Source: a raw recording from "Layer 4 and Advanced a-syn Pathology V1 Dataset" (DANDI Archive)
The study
Alpha-synuclein preformed fibrils, which seed Lewy-like aggregates, were injected into mouse primary visual cortex (V1), and neuronal calcium was imaged there in vivo months later. Control mice cannot be told apart in the files, so it is not known whether this mouse received fibrils.

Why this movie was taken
It is one of many recordings collected to follow V1 activity at an advanced stage of pathology; nobody chose it for what it shows, and it may be uneventful. Live Thy1-jRGECO1a mouse 1229, 12 months after injection, two-photon imaging. jRGECO1a is a red calcium indicator in excitatory neurons; it brightens when they fire and does not label aggregates. The run is labelled DG, read as drifting gratings; stimulus times are not stored. Left: fluorescence, fixed contrast. Right: same field, dF/F above each pixel's 30th percentile in the clip, 0% black to +30% white; fine speckle is noise and embossed edges are tissue motion. The clip covers 59.6 s in 150 frames, about 0.4 s apart, each averaging 4 raw frames (10 Hz), with rigid alignment and smoothing in time and space, so brief events are blurred. Bleaching is not corrected. No scale recorded; the view may be rotated or mirrored.

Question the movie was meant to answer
Which cells or regions, if any, change in calcium signal during the run, when, and are changes isolated or shared across the field?

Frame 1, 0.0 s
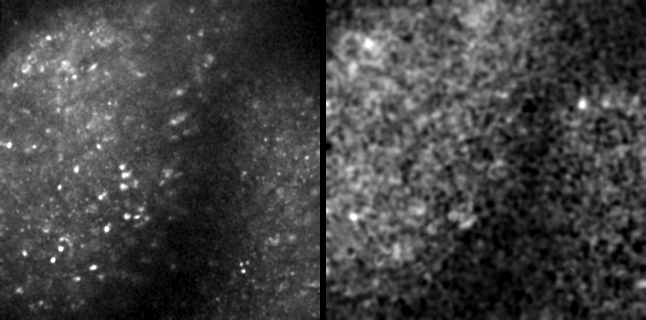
Excitatory neurons of mouse primary visual cortex fill this field, embedded in neuropil, the mesh of their dendrites and axons. When a neuron spikes, calcium enters through voltage-gated channels, binds jRGECO1a and brightens the cell; pumps and exchangers then clear it over hundreds of milliseconds. In healthy V1, drifting gratings recruit orientation-tuned subsets of cells, while arousal and locomotion modulate many together. The run tests whether that activity persists a year after injection, although neither fibril treatment nor aggregates can be read from these images.

At the start, few single cells stand out, but the neuropil is not quiet. A few faint rings fit somata with indicator in the cytoplasm and little in the nucleus. Many compact bright puncta stand out in raw fluorescence but mostly not in dF/F, so their brightness is not evidence of firing; jRGECO1a is known to collect, unresponsive, in lysosomes in V1 and in Thy1-jRGECO1a lines [PMC4846379, PMC6181368]. The dim band between the two labelled territories is probably the shadow of an overlying vessel. A handful of isolated spots exceed their own baselines, probably active cells or processes, and neuropil in the brighter, larger territory is diffusely raised by about 12%. That could be shared activity, but unbleached indicator at the clip's start would add to it.

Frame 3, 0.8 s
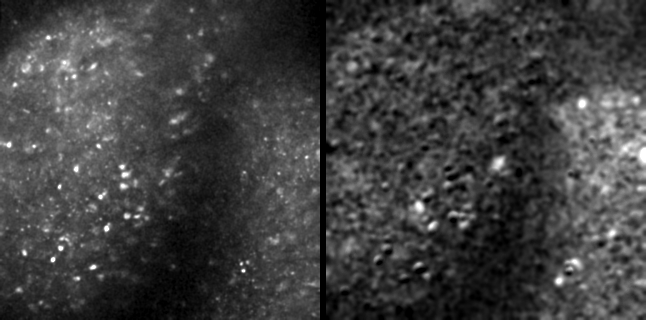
The neuropil beyond the shadowed band becomes more active, or at least brighter, as a territory: its dF/F climbs from about 7 to 14% by 0.4 s and stays there at 0.8 s, while the neuropil on the opposite side loses about a third of its initial elevation. Calcium entering many axons and dendrites there, probably through shared local or visual input, would produce such a diffuse rise. However, its edges follow the shadowed tissue, and paired light and dark edges appear around bright puncta, so a small axial shift or tilt, or a change in the overlying vessel, could also brighten one side and dim the other. Bleaching could help explain only the fall.

Against this background, a compact spot beside the band and another at the field margin brighten over the two steps, both to well over 30%. Both are candidate active cells or processes, the first more convincing because its surrounding neuropil stays dim. The spot at the upper border of the raised territory was already bright, so it did not start with this rise.

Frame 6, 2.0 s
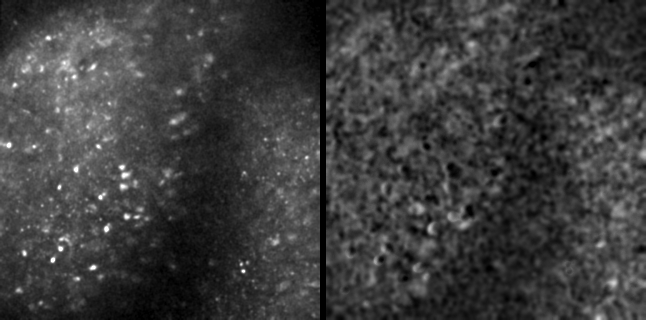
Activity beyond the shadowed band starts to wind down but does not end. Neuropil there slides from about 14% above its baseline at 0.8 s to 11% at 1.6 s and 10% at 2.0 s, so roughly two thirds of the rise remains. Jrgeco1a signal in mouse V1 halves in about 0.4 s once a visual stimulus ends [PMC4846379], so so slow a slide suggests input is continuing at a lower level rather than simply being cleared. The opposite neuropil recovers slightly as this side dims, from 7 to 8%. Both territories are therefore still well raised; the small exchange could reflect tissue tilt or axial movement, and bleaching alone would not produce the rise.

The compact spots fade on different schedules: the one at the territory's upper border is already weak at 1.2 s, the one beside the band falls mainly by 1.6 s, and the one at the field margin stays bright until 1.6 s before falling to about half its peak. Staggered decay strengthens the case that they are separate cells or processes ending their own calcium transients, although local movement could contribute. No comparably strong new source replaces them.

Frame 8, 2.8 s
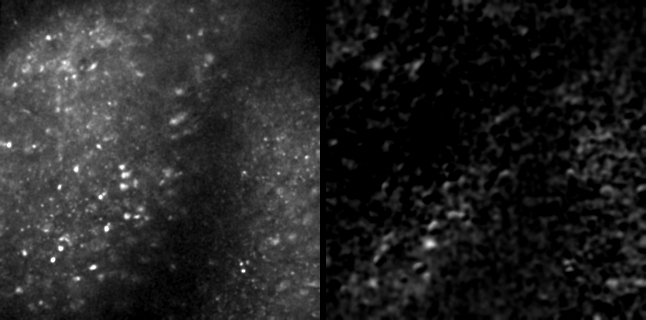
Neuropil activity appears to drop together across this patch of V1. In the large territory opposite the vessel-shadowed band, dF/F darkens patchily by 2.4 s, then falls mostly to or below its own baseline by 2.8 s. The neuropil beyond the band falls over the same two steps and by a similar amount, about 7 percentage points, ending slightly above its baseline. Loss of a shared input while calcium is cleared fits a fall this fast and this widespread. Axial movement or vessel dilation remains possible, since puncta staying nearly in place argues only against a large lateral shift, but a tilt that brightens one side and dims the other does not describe this step. Bleaching is too gradual to explain the drop.

Against this fall, a compact spot among the lower puncta brightens by 2.4 s and persists at 2.8 s. It lies beside, not on, a bright punctum and lacks a matching dark edge, so it is probably a neuron or process starting its own transient. Two weaker upper spots mainly stand out because their surroundings dim.

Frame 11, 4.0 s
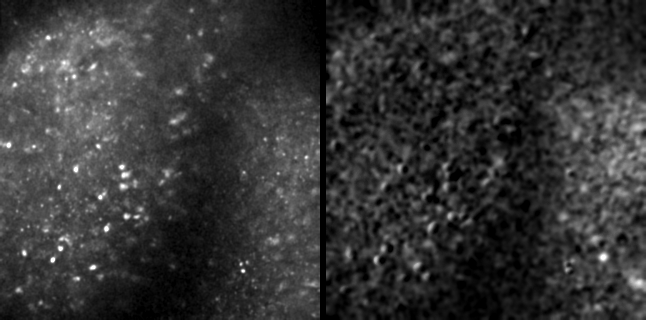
Neuropil activity appears to rebound across this patch of V1, most strongly beyond the vessel-shadowed band. The large territory opposite first sinks lower at 3.2 s. By 3.6 s the far side has brightened clearly while the opposite side has barely recovered; by 4.0 s both are up, to about 10% and 5%. Shared visual or arousal-related input reaching many axons and dendrites could do this, and a rise on both sides cannot be bleaching or a simple tilt exchange. Still, a 0.4 s lag is long for input spreading between neighbouring cortex, and paired edges sharpen around puncta, so axial movement may shape the pattern.

A compact, rounded spot beyond the band appears abruptly at 3.6 s and persists at 4.0 s, well above its neuropil. It is the strongest candidate here for a single neuron or process firing. A second, weaker source brightens alongside it at the nearby field margin. The lower-puncta transient decays gradually meanwhile, from about 25% to 20% at 3.2 s and 13% at 4.0 s, a slow fall that fits a waning train of spikes better than one brief event.

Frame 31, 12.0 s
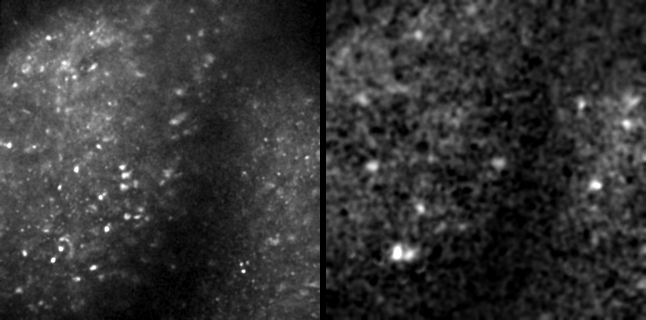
One excitatory neuron fires intensely, then the network settles into repeated shared swings with several cells joining each. Neuropil climbs to about 11% on both sides of the band at 5.6 s, and a soma in the large territory brightens from 5.2 s to about 80% above baseline at 6.0 s, its cytoplasm filling in as a ring around a dim nucleus beside a bright companion. A neighbour joins at 6.0–6.4 s. The soma is back near baseline by 7.2 s, as neuropil on both sides collapses too. A burst of spikes is the likely cause.

Neuropil surges again on both sides at 8.4–8.8 s, fades to a low near 10.4 s, below baseline only in the middle of the large territory, and recovers by 12.0 s. The lows at 3.2, 7.2 and about 10.4 s are 3–4 s apart, and spots in the mid-territory and beside the band return with successive surges. That suggests cells repeatedly reaching threshold under recurring input, perhaps visual. By 11.2–12.0 s the strongest sources are a close pair among the lower puncta, where a curved rim fits a cytoplasm-filled soma, and a source beyond the band different from the 4.0 s one.

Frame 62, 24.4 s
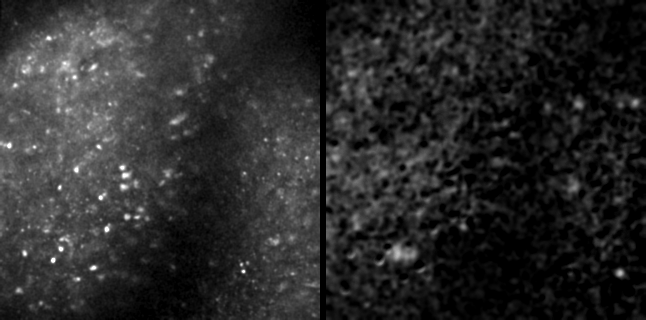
Shared drive keeps rising and lapsing across this patch of V1, and a different cell dominates each cycle. Beyond the shadowed band, a source brightens from 12.4 s to nearly 70% at 13.6 s and is gone by 14.8 s, probably a neuron firing a long burst; another flares near the lower margin as it fades. At 16.4–16.8 s the source beyond the band active at 12.0 s returns, and around 18.0 s the ring-shaped soma that fired at 6.0 s brightens again, more weakly. At 21.6 s a very bright source at the field margin rises with the neuropil there and fades by 22.4 s, while the large territory's neuropil stays low, an exchange that could be movement or input favouring one territory. The source beside the band returns too, supporting repeated recruitment of one cell or process.

Nearly the whole field falls to or below its own baselines around 15.2, 19.6 and 23.2 s, about 4 s apart as before. Such regular, field-wide lows with recovery between fit an input that is switched on and off; vessel dilation or axial movement could also dim the field, but bleaching could not. The lower-puncta pair reappears near 20 and 24 s, with paired edges nearby, so movement may contribute there.

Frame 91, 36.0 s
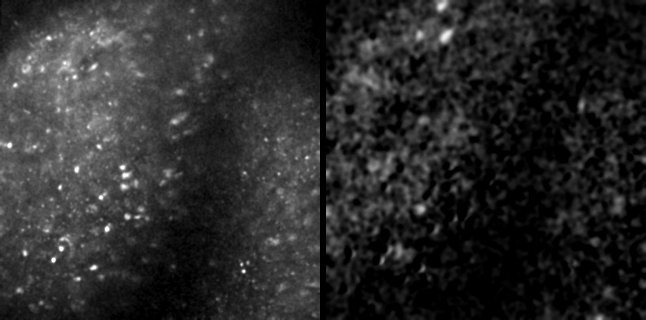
Activity passes from the tissue beyond the shadowed band to one strongly firing excitatory neuron or process in the large territory. Neuropil beyond the band surges to nearly 9% at 28.0 s, and the source there that was active at 12.0 and 16.4 s fires again at 28.8–29.6 s. After another field-wide low near 31.6 s, a compact source set between bright puncta in the large territory is up at 32.0 s, passes 40% at 32.8 s and is mostly gone by 34.0 s. A second or two of signal is long for a single spike, so a burst of spikes with slow calcium clearance is likely. It was active more weakly before and returns weakly from 35.2 s, supporting a recruited cell. Weaker sources at the far and lower margins overlap its peak and also fade.

The large territory's neuropil rises modestly with that source, then sinks to about baseline by 34.0–34.4 s as the tissue beyond the band brightens slightly. This small exchange allows some axial movement alongside lapsing input. From 35.6 s the neuropil recovers and two or three upper-border sources brighten sharply, probably cells recruited by shared drive. The lower-puncta patch is weaker and streaked, strengthening the movement explanation there.

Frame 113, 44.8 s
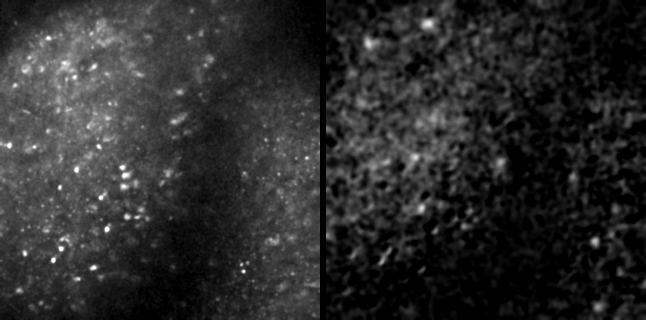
Shared drive rises, lapses and returns across this patch of V1, with different excitatory cells or processes joining each swing. The ring-shaped soma that fired so strongly at 6.0 s fires again at 37.6–38.4 s, to more than 35%, just after the neuropil beyond the band peaks. That neuropil peaks again at 40.4 s and drops by 41.2 s while the large territory climbs, an exchange that could be axial movement or input shifting between territories. The whole field is low around 43.2 s and recovery builds mainly in the large territory from 44.0 s. Lows near 39.2 and 43.2 s continue the 4 s spacing; a rhythm this regular fits gratings alternating with blanks better than drifting arousal, although stimulus times are not available to prove it.

The cell or process between the bright puncta, strong at 32 s, peaks again at 41.2–41.6 s and returns weakly by 44.4 s. Upper-territory sources take turns at separate sites: one rises at 41.6 s and outlasts the neuropil's fall, which a regional dimming or brightening cannot explain; another peaks at 44.0 s, and others at 44.8 s. Far-margin sources fire, if real, mainly at 37.2 and 40.8 s.

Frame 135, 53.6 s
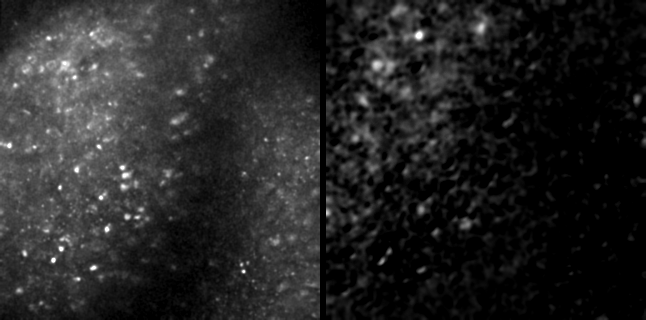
Shared activity lapses and returns twice across this patch of V1, with individual cells or processes firing in turn. The best evidence for firing comes first: a compact source beyond the band brightens from 47.2 s to nearly 50% at 47.6–48.0 s and fades by 49.2 s, its outline showing as a small ring in raw fluorescence, while neuropil around it is only weakly raised. It had been active more weakly at 44.8 s. Neuropil in the large territory is low at 46.8 s, raised at 49.6 s, and below baseline again at 50.8–51.2 s, while by 51.6 s tissue beyond the band brightens along with two compact sources there. Both sides are slightly raised at 52.0 s; then the far side drops as the upper large territory climbs, by axial movement, tilt or changing input.

A compact source in the outer large territory is faint during the low, intense at 52.8–53.2 s and fading by 53.6 s as surrounding neuropil stays raised. An upper-border source rises at 53.2 s and is brightest at 53.6 s, beside a newly active pair. Such staggered timing suggests separate cells or processes. The one between bright puncta returns around 49.6 and 52.0–52.8 s. Streaked edges around the lower puncta still indicate movement.

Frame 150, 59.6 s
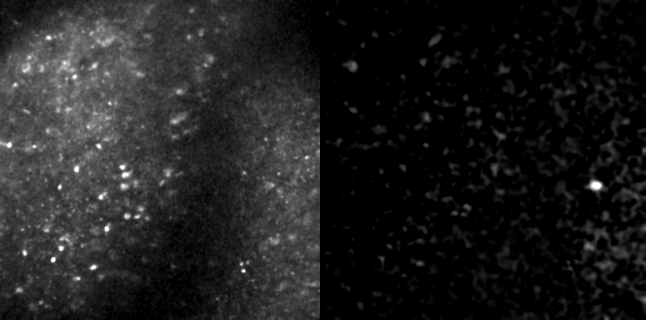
Shared activity lapses, returns briefly in the large territory and lapses again, and the clip ends with one cell or process firing strongly beyond the shadowed band. Neuropil in the large territory is low at 54.4–55.6 s, peaks weakly at 56.4 s, contracts toward its upper middle by 57.6 s and is gone by 58.0 s, as the far side brightens weakly. That exchange, with streaked edges around the lower puncta at 56.8–57.2 s, allows for movement as well as changing input. The lows near 54.8 and 58.8–59.2 s keep the roughly 4 s spacing to the end.

A compact mid-territory source, at a site active at 45.2 s and distinct from the one that peaked at 32.8 s, peaks at 57.2 s and vanishes by 58.0 s, probably a local calcium transient riding on the swing. The source beyond the band is stronger evidence: it appears at 59.2 s while nearly the whole field is below baseline and becomes intense at 59.6 s, at the site that fired at 12.0 and 29.2 s. A regional shift cannot easily explain that, although its decay is not recorded. Over the run, single-cell transients are the firmest signals; the shared swings are small but too regular to be random drift.

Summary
Excitatory neurons in V1 fire when shared synaptic drive takes them past threshold. Calcium entry then brightens jRGECO1a, and clearance dims it. In this movie, single somata or processes brightened for about 1–2 s over neuropil that rose and fell about every 4 s. The strongest event was a ring-shaped soma in the large territory, up about 80% at 6.0 s; it fired again more weakly at 18.0 and 38.0 s. Sources beyond the shadowed band reached nearly 70% at 13.6 s and 50% at 47.6 s, and a margin source nearly 50% at 21.6 s. The source between bright puncta peaked at 32.8 s and returned at 41.6 s. Several separated sources were active together at 12.0 s. At 59.6 s one source beyond the band was intense while most of the field was low. Field-wide lows recurred from 3.2 s to the end. The two territories mostly moved together; at some steps, such as 41.2 s, one rose as the other fell, so movement may add to the swings.

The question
The movie answers much of it. Isolated changes are clear: the sources at 6.0, 13.6, 21.6, 32.8, 47.6, 53.2 and 59.6 s all rise well above their surroundings. Most last a second or two, although the final one is cut off. Shared changes are smaller and rhythmic: neuropil across most of the field carries a 4.0 s cycle, a few percent in size, with lows around 3, 7, 11, 15, 20 and 23 s and onward. This is probably the response to gratings switching on and off, because bright puncta that report no calcium do not follow it as a change of focus or absorption would require. Three of four other grating runs examined also have a 4.0 s cycle. One spontaneous run lacks it, but so does the grating run from that same mouse, so that control is weak. Without stimulus times the link is an inference, and the movie cannot show an effect of pathology.

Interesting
First, the 4 s cycle. In healthy mouse V1, neuropil responds to gratings more reliably than single cells do [PMC5519560], which fits a steady neuropil rhythm with cells joining only some cycles. I am confident of the rhythm and fairly confident it is visual; recorded stimulus times would settle it.

Second, the same sites are recruited repeatedly. The source at 59.6 s also fired at 12.0, 29.2 and 51.6 s, and the ring-shaped soma at 6.0, 18.0 and 38.0 s. Patterns of active sites resemble each other most at separations of 12, 32 and 44 s, all multiples of 4 s, as if particular gratings were returning. That resemblance is weak, barely above chance; aligning cells to the orientation shown would test it.

Third, many bright puncta keep nearly constant fluorescence while neighbouring sources flare. Lysosomal indicator is the likely explanation, since jRGECO1a puncta in V1 colocalize with LAMP-1 and respond little [PMC4846379], and this Thy1 line's relatives show the same [PMC6181368]. Age-related lipofuscin could add to it after a year; emission spectra, indicator-negative littermates and LAMP1 staining would distinguish these.

